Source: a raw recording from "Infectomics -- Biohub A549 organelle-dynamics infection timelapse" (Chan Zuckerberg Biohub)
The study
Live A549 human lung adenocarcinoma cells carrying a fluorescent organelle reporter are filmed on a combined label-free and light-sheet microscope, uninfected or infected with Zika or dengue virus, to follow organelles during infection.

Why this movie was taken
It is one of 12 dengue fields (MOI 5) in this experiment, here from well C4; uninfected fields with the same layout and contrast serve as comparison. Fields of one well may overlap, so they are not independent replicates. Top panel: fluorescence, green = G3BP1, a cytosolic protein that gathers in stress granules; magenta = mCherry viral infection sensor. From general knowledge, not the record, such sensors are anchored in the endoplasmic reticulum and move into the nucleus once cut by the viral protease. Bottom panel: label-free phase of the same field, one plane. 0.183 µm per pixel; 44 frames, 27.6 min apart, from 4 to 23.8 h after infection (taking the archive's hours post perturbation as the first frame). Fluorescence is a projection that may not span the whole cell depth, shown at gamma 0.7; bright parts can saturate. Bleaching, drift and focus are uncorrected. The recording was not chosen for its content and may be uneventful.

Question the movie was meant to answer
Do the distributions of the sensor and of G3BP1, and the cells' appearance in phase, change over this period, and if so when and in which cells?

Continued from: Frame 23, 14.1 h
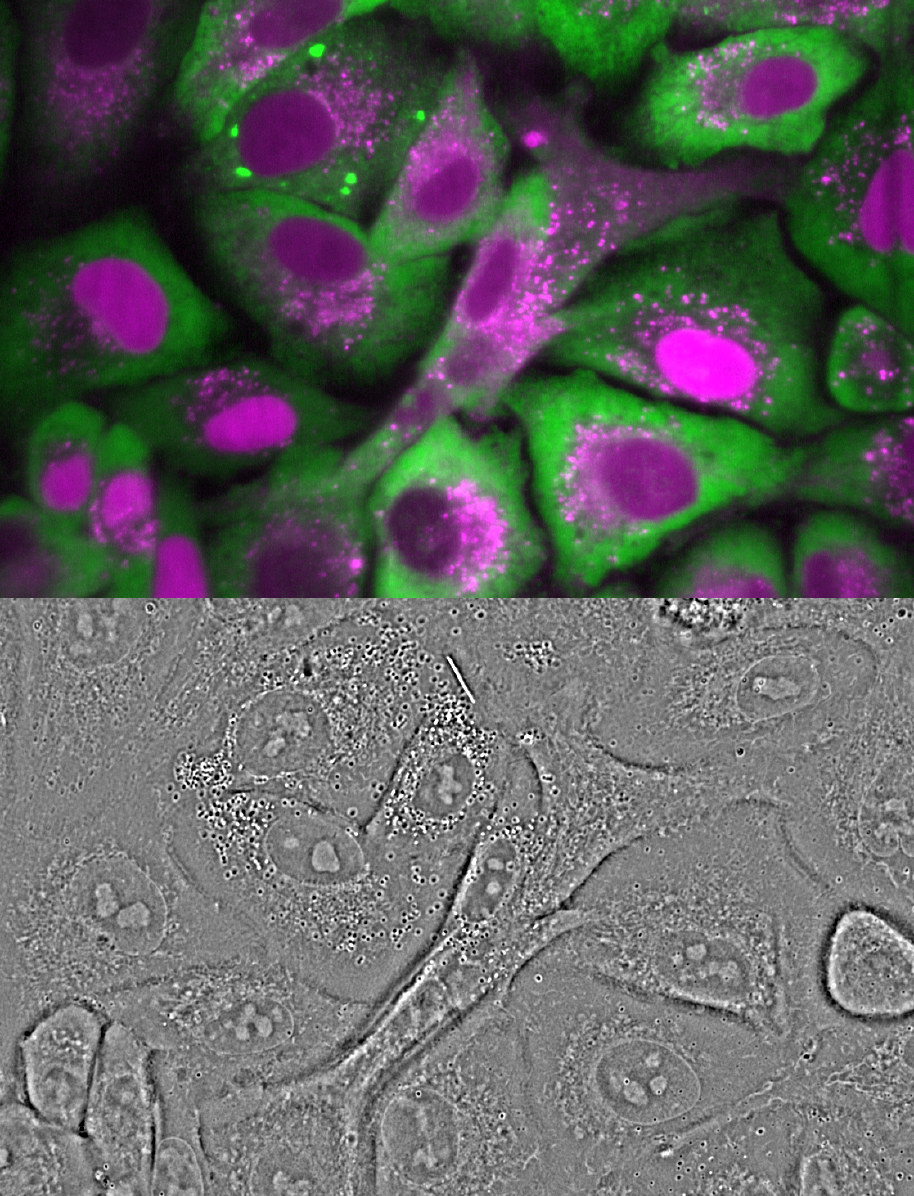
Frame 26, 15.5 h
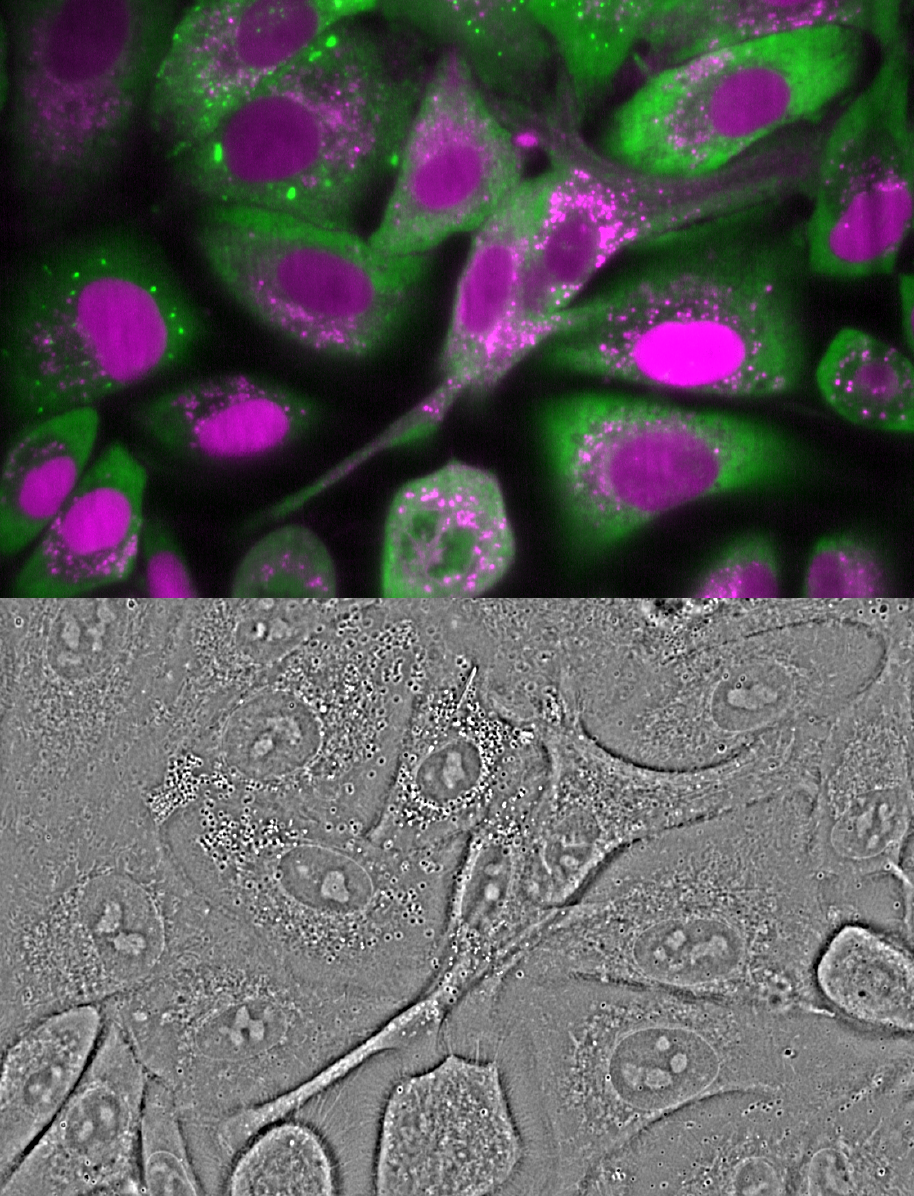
Stress granules now form in more cells, including one with prior protease signal. The left-hand cell whose nuclear sensor had already risen assembles small peripheral G3BP1 foci by 14.6 h and keeps them through 15.5 h. Here the presumed cleavage precedes granules, whereas the droplet-rich upper-left cell did the reverse, so the two responses need not follow a fixed order. That cell retains large granules, and small foci appear in cells along the top edge by 15.1 h. The oval nucleus, near saturation, still has no granules around it.

The lower G3BP1-rich cell keeps a dark, intact nucleus until 15.1 h, then contracts on retraction fibres and loses its nuclear boundary: probably mitotic entry, though early death is possible. Its left neighbour rounds simultaneously. A right-edge cell with a sensor-positive nucleus also rounds at 14.6 h, losing its nuclear boundary, and is flat with a sensor-positive nucleus again by 15.5 h. This was probably a division, so nuclear sensor need not stop the cycle.

One nucleus of the binucleate cell moves ahead into the fan, passing beside the nucleus of the overlying droplet-poor daughter, with puncta gathering around it, while the opposite process thins. Other lower cells stay spread in phase, so their dimmer G3BP1 margins probably reflect focus.

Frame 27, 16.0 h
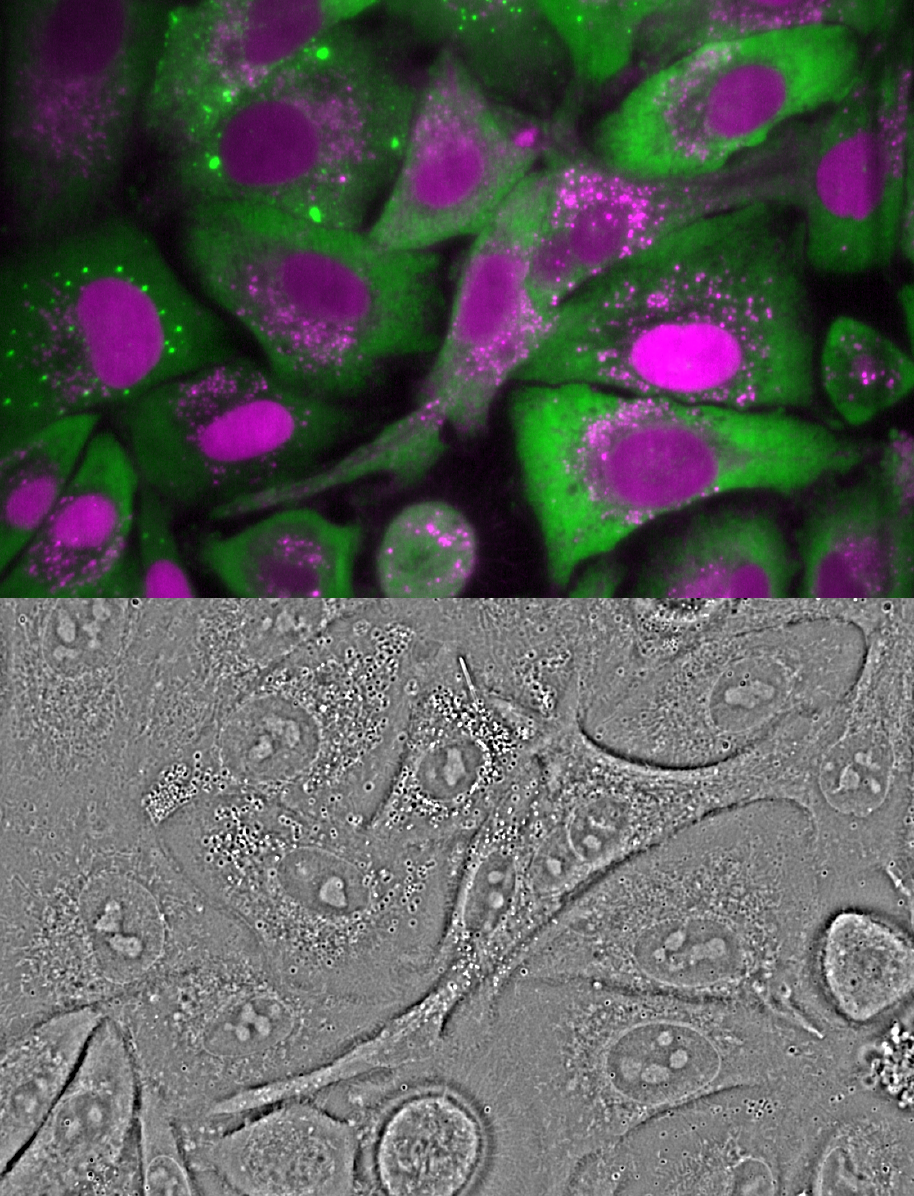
The lower rounding cell completes its contraction into a smooth, unblebbed sphere with no visible nuclear boundary, which strengthens the case for mitosis. No metaphase plate is evident, so death by rounding is not fully excluded. Its left neighbour has instead flattened into a polygon; it may be a daughter whose sister lies out of view, or a cell that rounded only briefly.

The sensor-positive left-hand cell intensifies its stress response, with brighter, more numerous G3BP1 foci now ringing much of the nucleus, probably as more untranslated mRNA condenses. The droplet-rich upper-left cell keeps its large granules, while the oval-nucleus cell still has none.

In the binucleate cell, the second nucleus now follows the first into the fan and appears as a partly hidden body just behind it. The adjacent nucleus nearer the thin process belongs to the overlapping daughter cell. A highly refractile, G3BP1-poor clump at the right edge is probably dead-cell remains of unknown origin. The lower cells' broad G3BP1 margins return, supporting focus rather than protein loss.

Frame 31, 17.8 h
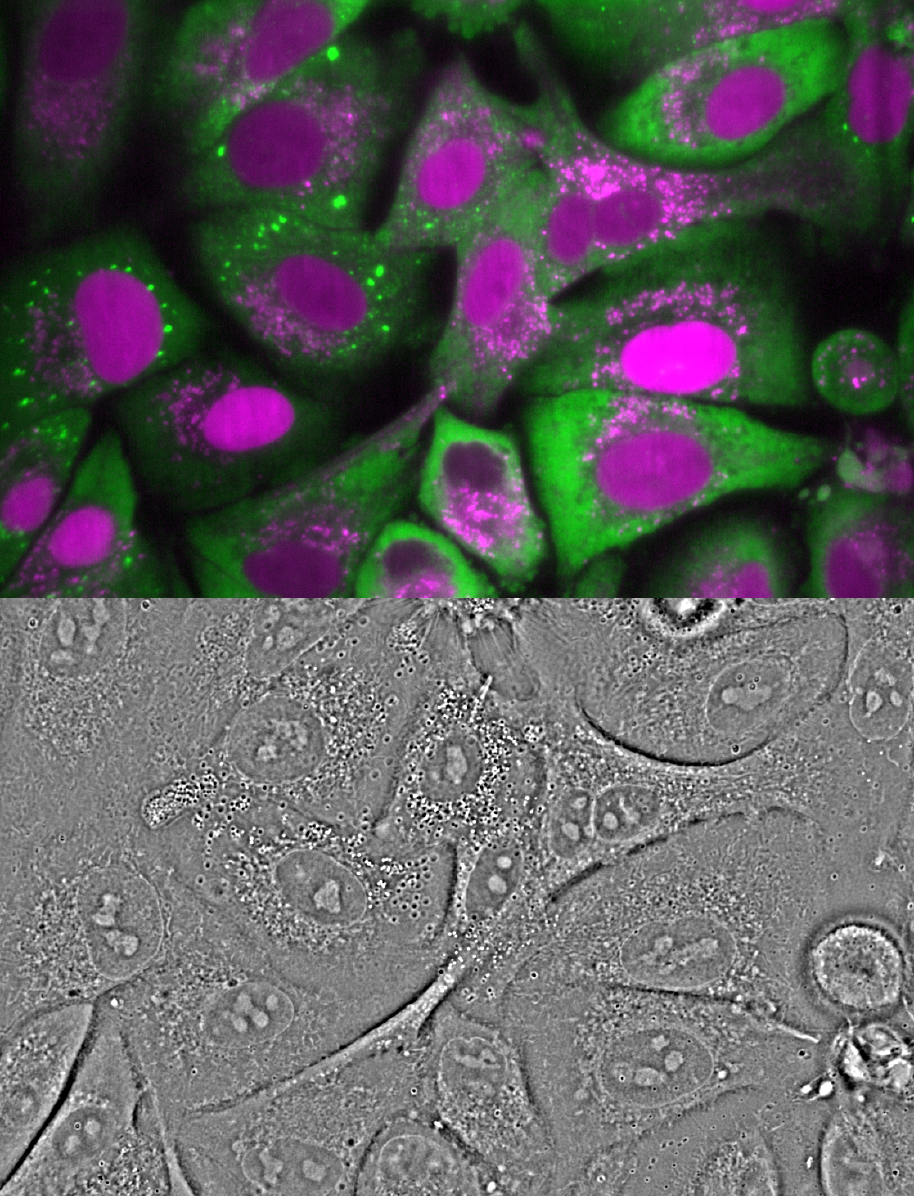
Granules in the oval-nucleus cell show that a strong protease signal does not prevent a stress response. The cell assembles many fine G3BP1 foci by 16.4 h, still has many, somewhat larger, at 16.9 h, and is almost clear by 17.4 h. Such quick disassembly fits restored translation or viral suppression.

The droplet-rich cell below the upper-left one starts its own response by 17.4 h, and its foci enlarge by 17.8 h. The upper-left cell is down to a few large granules, while the left-hand cell retains its ring. A lower-left cell with a sensor-positive nucleus also gains foci.

The rounded lower cell was mitotic: two daughters appear by 16.4 h and flatten. Their re-formed nuclei stay darker for the sensor than the cytoplasm, so cleavage is probably low.

Both nuclei of the binucleate cell now lie side by side in the fan, each with its own envelope and nucleoli, and the process they left holds no nucleus. The cell has therefore carried its nuclei across its own length, probably by microtubule motors or actomyosin. A top-edge cell that had held G3BP1 foci since about 15.1 h contracts with a scalloped border by 17.8 h, probably dying, although it leaves view before this can be confirmed.

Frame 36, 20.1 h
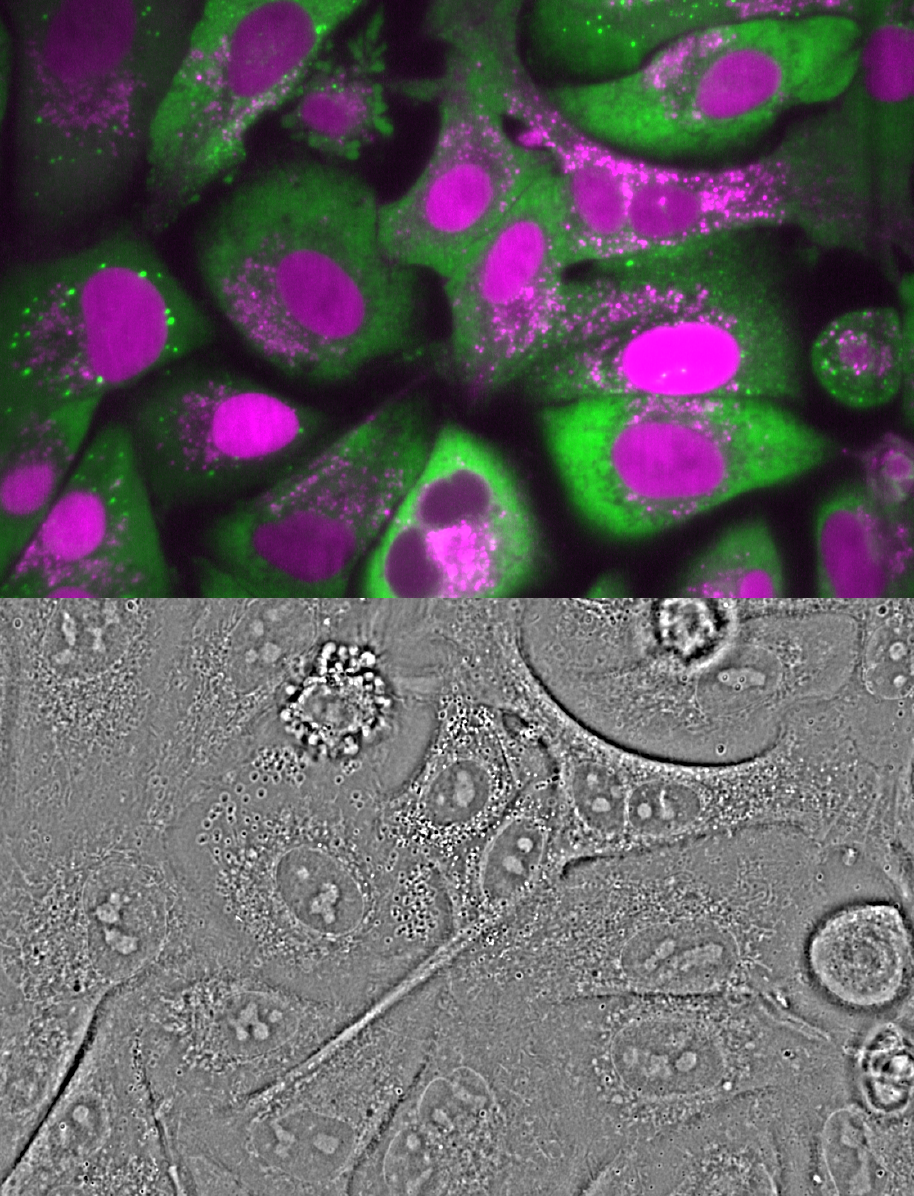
The droplet-rich upper-left cell, which had carried stress granules since about 11 h, now dies, the second closely followed granule-forming cell to do so. It is flat at 19.2 h, then contracts by 19.7 h into a shrinking, lobed mass with refractile edges, which fits apoptosis. Prolonged translation arrest may have contributed, but other granule-forming cells survive, so the link remains a guess. The droplet-rich cell below has granules until about 19.2 h, then clears them by 19.7 h, a response of roughly 2 h that ends without death. The left-hand cell keeps its foci. The compact right-hand cell, though still poorly spread, forms its first G3BP1 foci by 19.2 h, and the second of the two adjacent lower-left cells carries foci as well.

The lower daughters, separated by a dark border at 17.8 h, share one outline and a common pool of sensor puncta from 18.3 h onward. The likeliest cause is failed cytokinesis, with the cleavage furrow regressing to leave a binucleate cell; tight overlap or fusion is possible. Both nuclei stay sensor-poor.

The two central cells' nuclei, daughters of the division at 8.6 h, gain a further 30 to 50% in sensor signal from 17.8 to 20.1 h without shrinking. Cleavage is therefore probable in both.

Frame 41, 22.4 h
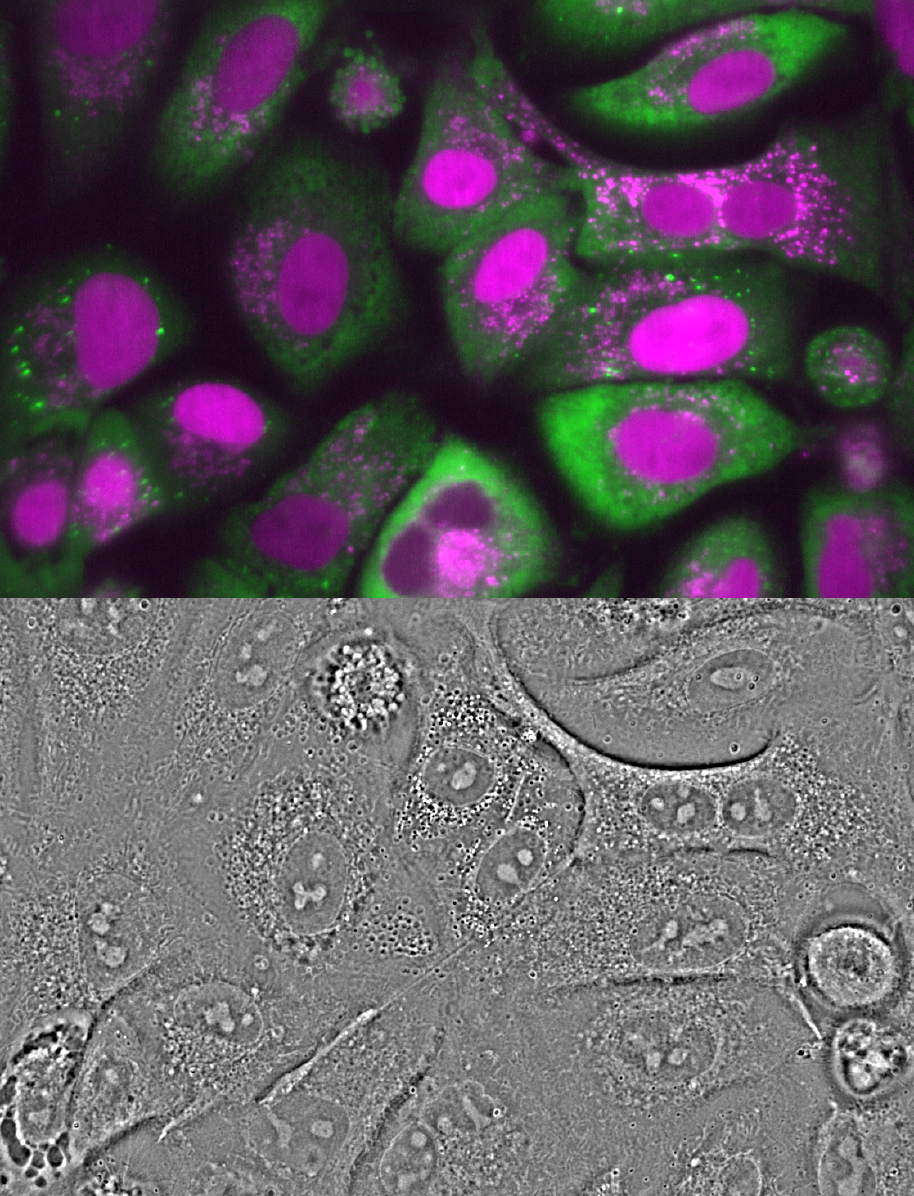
The oval-nucleus cell mounts a second stress response, about 3 h after clearing its first, so its disassembly at 17.4 h was a pause rather than lasting suppression. It has barely a focus at 20.1 h, many fine G3BP1 foci by 20.6 h, fewer and larger ones by 21.5 h, and few by 22.4 h. In hepatitis C-infected cells, similar granule cycles come from PKR phosphorylating eIF2α and GADD34-PP1 reversing it; a comparable feedback is plausible here. The left-hand cell instead keeps its granules, increasingly on one side.

The dying upper-left cell shrinks to a small ball with fading G3BP1 and does not re-spread, supporting death. At lower left, a cell with a sensor-positive nucleus acquires large vacuoles or blebs along its border from 21.5 h, possibly early death, though its nucleus remains intact.

The two central nuclei hold or slightly increase their sensor signal. The lower binucleate cell stays undivided with dark nuclei, consistent with failed cytokinesis.

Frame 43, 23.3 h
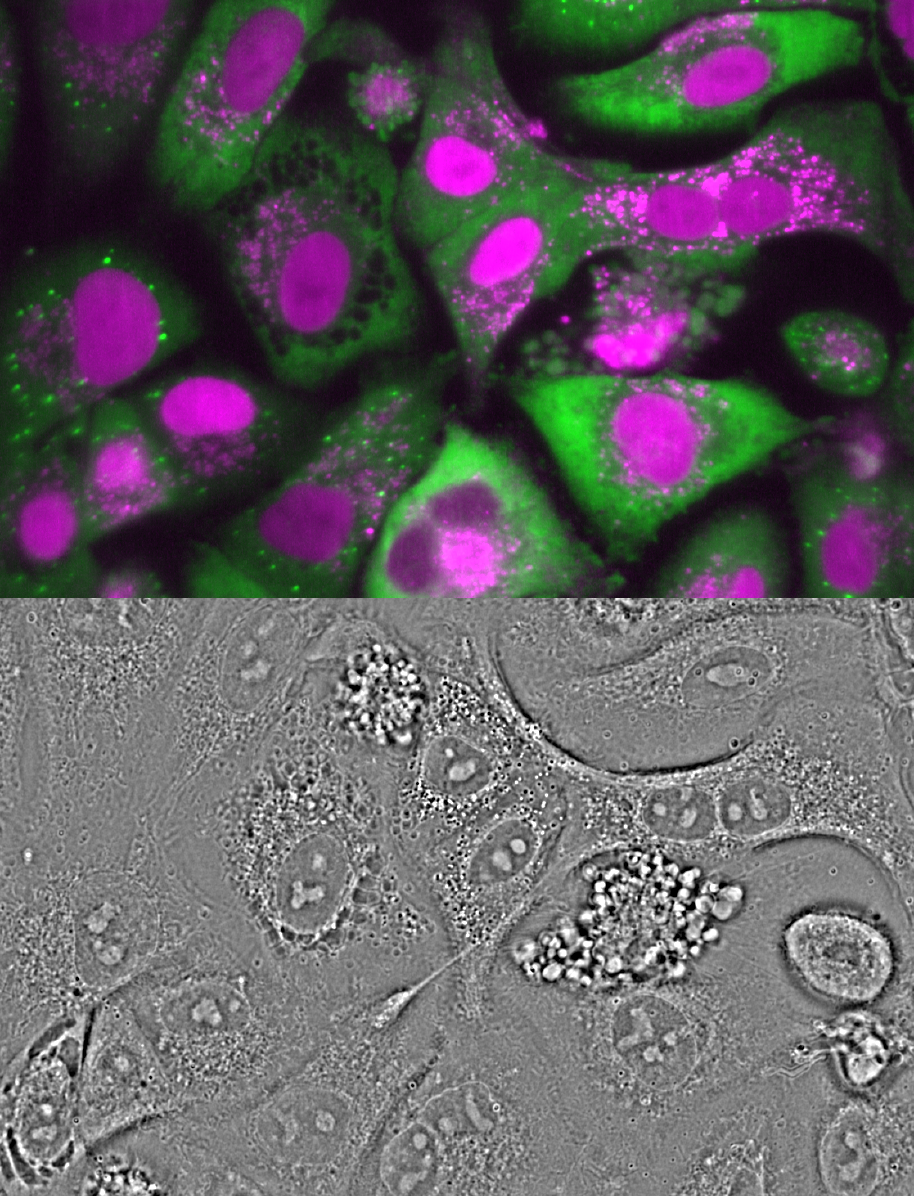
The oval-nucleus cell, which carried the strongest protease signal and two rounds of stress granules, now dies, at least the third granule-forming cell to do so. It is flat at 22.4 h. By 22.9 h it has pulled in one side, leaving spiky retraction fibres, and has lost nearly all its G3BP1 foci, while its nucleus still looks intact. By 23.3 h it is a cluster of blebs around a shrunken, irregular sensor-bright mass, probably a collapsed nucleus. Contraction, then blebbing, within an hour fits apoptosis, with caspase-activated actomyosin a likely driver. Dim G3BP1 remains in the blebs, so they have not fully emptied. Infection is a likely cause, but whether the granules contributed remains unknown.

The large cell left of centre turns the few small peripheral holes visible at 22.4 h into a broad belt of enlarging vacuoles that exclude G3BP1, possibly swollen endosomes or ER, while its nucleus stays intact. The elongated lower cell with a dim nucleus gains G3BP1 foci by 22.9 h, a new stress response. The two central nuclei now approach saturation for the sensor, so the protease signal is still building there. The lower-left cell's vacuoles partly recede, weakening the early-death reading.

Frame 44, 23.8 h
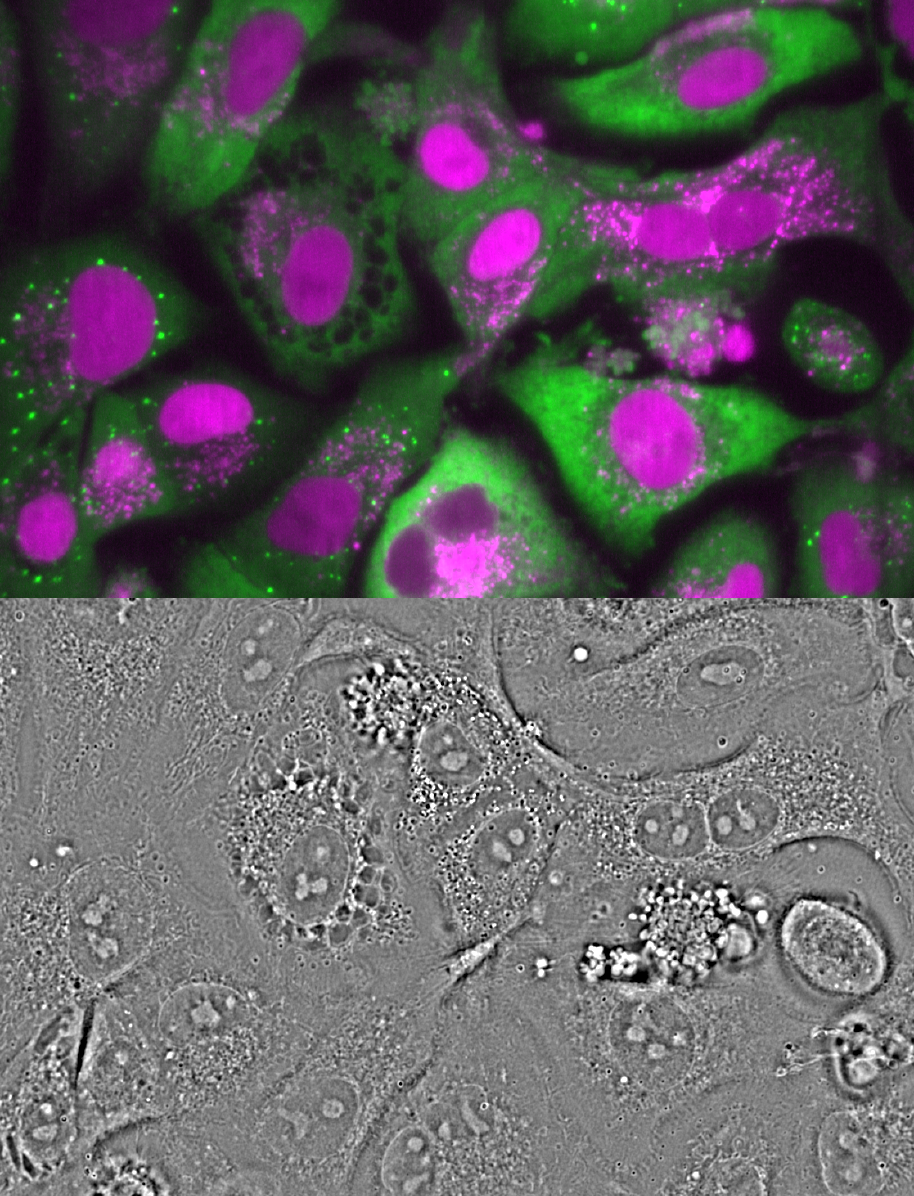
The oval-nucleus cell completes its breakdown in the apoptotic pattern. Its blebs draw together into a smaller cluster, a group of them separates as probable apoptotic bodies, and the irregular sensor-bright mass gives way to a compact, smooth body at one edge, most likely condensed nuclear material. Pale G3BP1 remains in the blebs. The dead cell near the top loses most of its remaining sensor signal, through leakage or by lifting out of the projection.

In the large cell left of centre, the peripheral vacuoles become fewer, larger and tightly packed, which suggests fusion or continued swelling. Its nucleus and nucleoli stay intact, so it is stressed but not visibly dying.

G3BP1 foci persist in the left-hand and elongated lower cells and sharpen in the compact right-hand cell. The G3BP1-rich cell has a sensor-positive nucleus but no granules, while the lower binucleate cell keeps dark nuclei. At 23.8 h, neighbours thus remain at different stages, and nuclear sensor, granules and death do not follow one fixed sequence.

